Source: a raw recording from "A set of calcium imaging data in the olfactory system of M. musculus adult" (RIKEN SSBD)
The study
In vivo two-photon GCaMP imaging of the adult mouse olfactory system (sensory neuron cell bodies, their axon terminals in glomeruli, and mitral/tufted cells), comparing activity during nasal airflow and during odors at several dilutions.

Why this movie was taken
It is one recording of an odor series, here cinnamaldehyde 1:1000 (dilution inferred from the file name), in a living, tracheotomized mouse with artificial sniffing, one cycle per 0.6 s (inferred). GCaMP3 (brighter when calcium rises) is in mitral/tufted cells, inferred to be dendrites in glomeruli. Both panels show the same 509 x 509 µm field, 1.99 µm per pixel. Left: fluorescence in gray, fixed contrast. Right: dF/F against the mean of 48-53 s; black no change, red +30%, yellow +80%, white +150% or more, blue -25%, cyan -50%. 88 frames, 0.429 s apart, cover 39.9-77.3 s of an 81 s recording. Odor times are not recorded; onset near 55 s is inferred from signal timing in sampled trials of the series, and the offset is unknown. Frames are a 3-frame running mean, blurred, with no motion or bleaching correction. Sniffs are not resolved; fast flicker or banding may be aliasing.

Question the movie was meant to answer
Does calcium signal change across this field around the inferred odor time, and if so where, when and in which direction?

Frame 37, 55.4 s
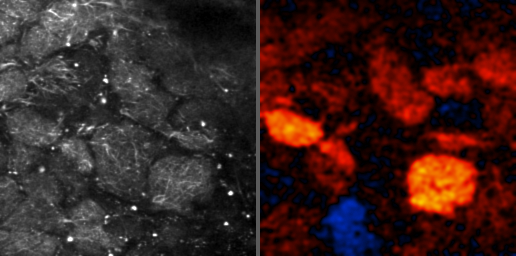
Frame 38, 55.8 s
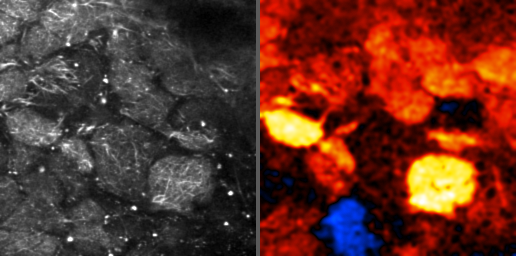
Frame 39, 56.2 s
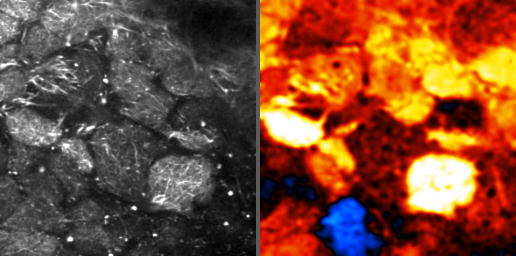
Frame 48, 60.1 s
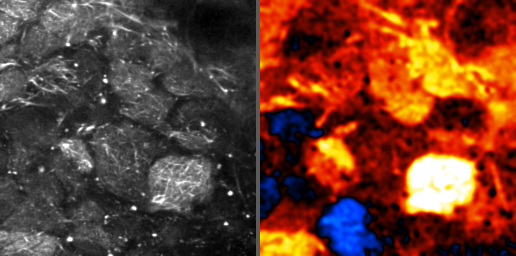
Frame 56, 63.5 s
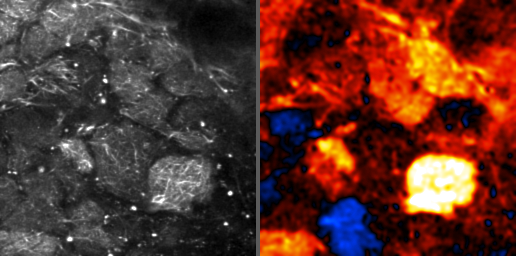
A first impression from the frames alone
One glomerulus goes on, off and on again, with a long plateau after the presumed odor end. Seen: the tuft rises to about 150% by 56.2 s, is near reference by 58.8 s, sits slightly below it through the rest of the presumed odor period, then crosses reference at 69.1 s and reaches about 65-75%, staying high for several seconds. The same outline is active both times. Reactivation starts about 1.5 s after the other glomeruli begin to switch off and then builds over about 3 s, too slow and too long for ordinary rebound. Inference: the input may signal only within a concentration window. Receptor neurons would fire as odorant rises, enter depolarization block or strong adaptation at the full dose, and fire again as residual odorant clears from the mucus. The long plateau would then need a slow odorant tail. The alternative is strong presynaptic or periglomerular inhibition that is lifted when other glomeruli fall silent. The general ideas of adaptation and inhibition are known; a full on-off-on cycle in one tuft is a sharp test case.

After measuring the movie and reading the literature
One smell-map unit fires, falls silent, then refires
In three of three trials in one mouse, one glomerulus responded strongly for about two seconds at the presumed start of cinnamaldehyde, fell silent, and switched back on for at least eight seconds as most others switched off; what silenced it is untested.

The cause of this event is untested: there are no sensory-terminal, dose-series, blank-air or drug recordings of this field and no stimulus log. The event itself is secure. In 3 of 3 trials in one mouse, one glomerulus at the left edge rises to about +213%, collapses within about two seconds, sits 6-8% below reference for the rest of the presumed odor, and dips to about -13% as the field switches off. It then crosses reference at 68.8 s and reaches a plateau near +88% that outlasts the movie. It is the only one of 12 traced regions to do so, and every pixel meeting an on-off-on rule lies in its outline. The reader's sequence was right; its amplitudes were low, the first limited by the display.

The trials agree to 0.04 s at the second crossing, yet their frame noise is uncorrelated, so they are separate recordings. Outline and filaments match between the two responses, which argues strongly against stacked structures. Averaging blurs timing by about 0.4 s and the offset shrinks dF/F; neither creates the sequence.

The late response is probably paced by airflow. A line near 0.66 Hz, where the inferred 0.6 s sniff would alias, is weak before odor, falls to a third in the silence and is about four times baseline in the plateau. This speaks against free-running rebound but does not separate lingering odorant from airflow with raised gain. A bright, weakly responding region carries a constant smaller line, so part of it exists without odor.

Two explanations remain close. In the reader's, receptor neurons fall silent at full dose and refire as odorant clears. In the other, slow inhibition in the bulb silences the tuft and then fades while drive lingers. I first favoured the receptor account because the late rise lags the field. A direct test went against that argument: a simple model of inhibition following field activity, with a time constant near 5 s and a drive tail near 9 s, gives the full on-off-on in 3 of 3 trials, R2 0.94-0.95. It undershoots the first peak and assumes the odor times, so it shows only that inhibition is sufficient. Nor is the onset uniquely early, so a specially sensitive input is not shown. Both accounts need drive outlasting the odor, for which one region still a quarter to two fifths above reference at the end gives modest support.

The nearest paper opened, PMC13066794, reports long OFF activity in mouse mitral/tufted glomeruli, in ensembles nearly exclusive of ON ones. What is left as new is one glomerulus doing both, with silence between. The search was limited and the source paper unavailable.

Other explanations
1. Receptor-level concentration window (adaptation or depolarization block at full dose, refiring as odorant clears): about 33%. For: estimated drive stops by about 57.5 s; the sniff-rate line falls to a third of baseline in the silence; others switch off in a staggered order. Against: inhibition explains the silence as well; the onset is not uniquely early, so high sensitivity is not shown; the rising plateau needs odorant to stay in the window for at least 8 s.

2. Pure OFF or rebound excitation within the bulb: about 12%. For: second-scale OFF activity is known in mouse glomeruli. Against: sniff-rate line and no decay in the plateau.

3. Delivery feature at valve-off (contaminant, second odor, pressure): about 6%. It would also repeat in every trial; no logs.

4. Two structures at different depths: about 2%; footprint and texture match.

5. Motion, focus, neuropil, copied files: about 1%.

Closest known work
NEAREST: PMC13066794 (passages opened). Same: two-photon imaging of mouse mitral/tufted glomerular dendrites with long OFF activity; authors favour release of inhibition. Differs: 5 s odor; ON and OFF ensembles nearly mutually exclusive, whereas here one glomerulus does both with a silent gap. That combination is what is left as new.

PMC11908152 (passages opened). Same: mitral/tufted glomeruli rise then fall with dose, more in sensitive ones, attributed to inhibition. Differs: amplitudes across doses, explicitly not rapid adaptation; no match for offset or rebound.

PMC3578271 (passages opened). Same: OFF responses in 2% of responding glomerular regions. Differs: juxtaglomerular cells; no on-off-on in the passages read.

PMC8059884 (passages opened). Same: transient and biphasic glutamate drive to mitral/tufted dendrites. Differs: no reactivation in the passages read.

PMC8369031 (passages opened), review. Receptor firing becomes transient at high dose; terminal calcium is tonic in all cited studies but Lecoq 2009.

PMC9925048 (passages opened). Locust receptor offset motif, but inhibited during the odor.

Not open: Lecoq 2009 (PMC6666444) and the odor-afterimage paper PMC3761593.

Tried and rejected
- My own first argument, that the late build-up lags the field by too much for inhibition: withdrawn. Slow inhibition fits in 3 of 3.
- My claim that an early onset shows a sensitive input: withdrawn, since several regions start within a frame.
- Copied recordings: rejected by noise correlation with a positive control.
- Two tufts: rejected by footprint and texture. Drift, neuropil: rejected.
- Sniff-rate line as motion only: it follows each glomerulus's activity (R185 0.07 in odor, at most 0.004 late; target the reverse), but a bright weakly responding region keeps a constant 0.03 line in every window, so part of the line exists without odor.
- Absolute sniff phase not interpreted. One search lost to the quota.

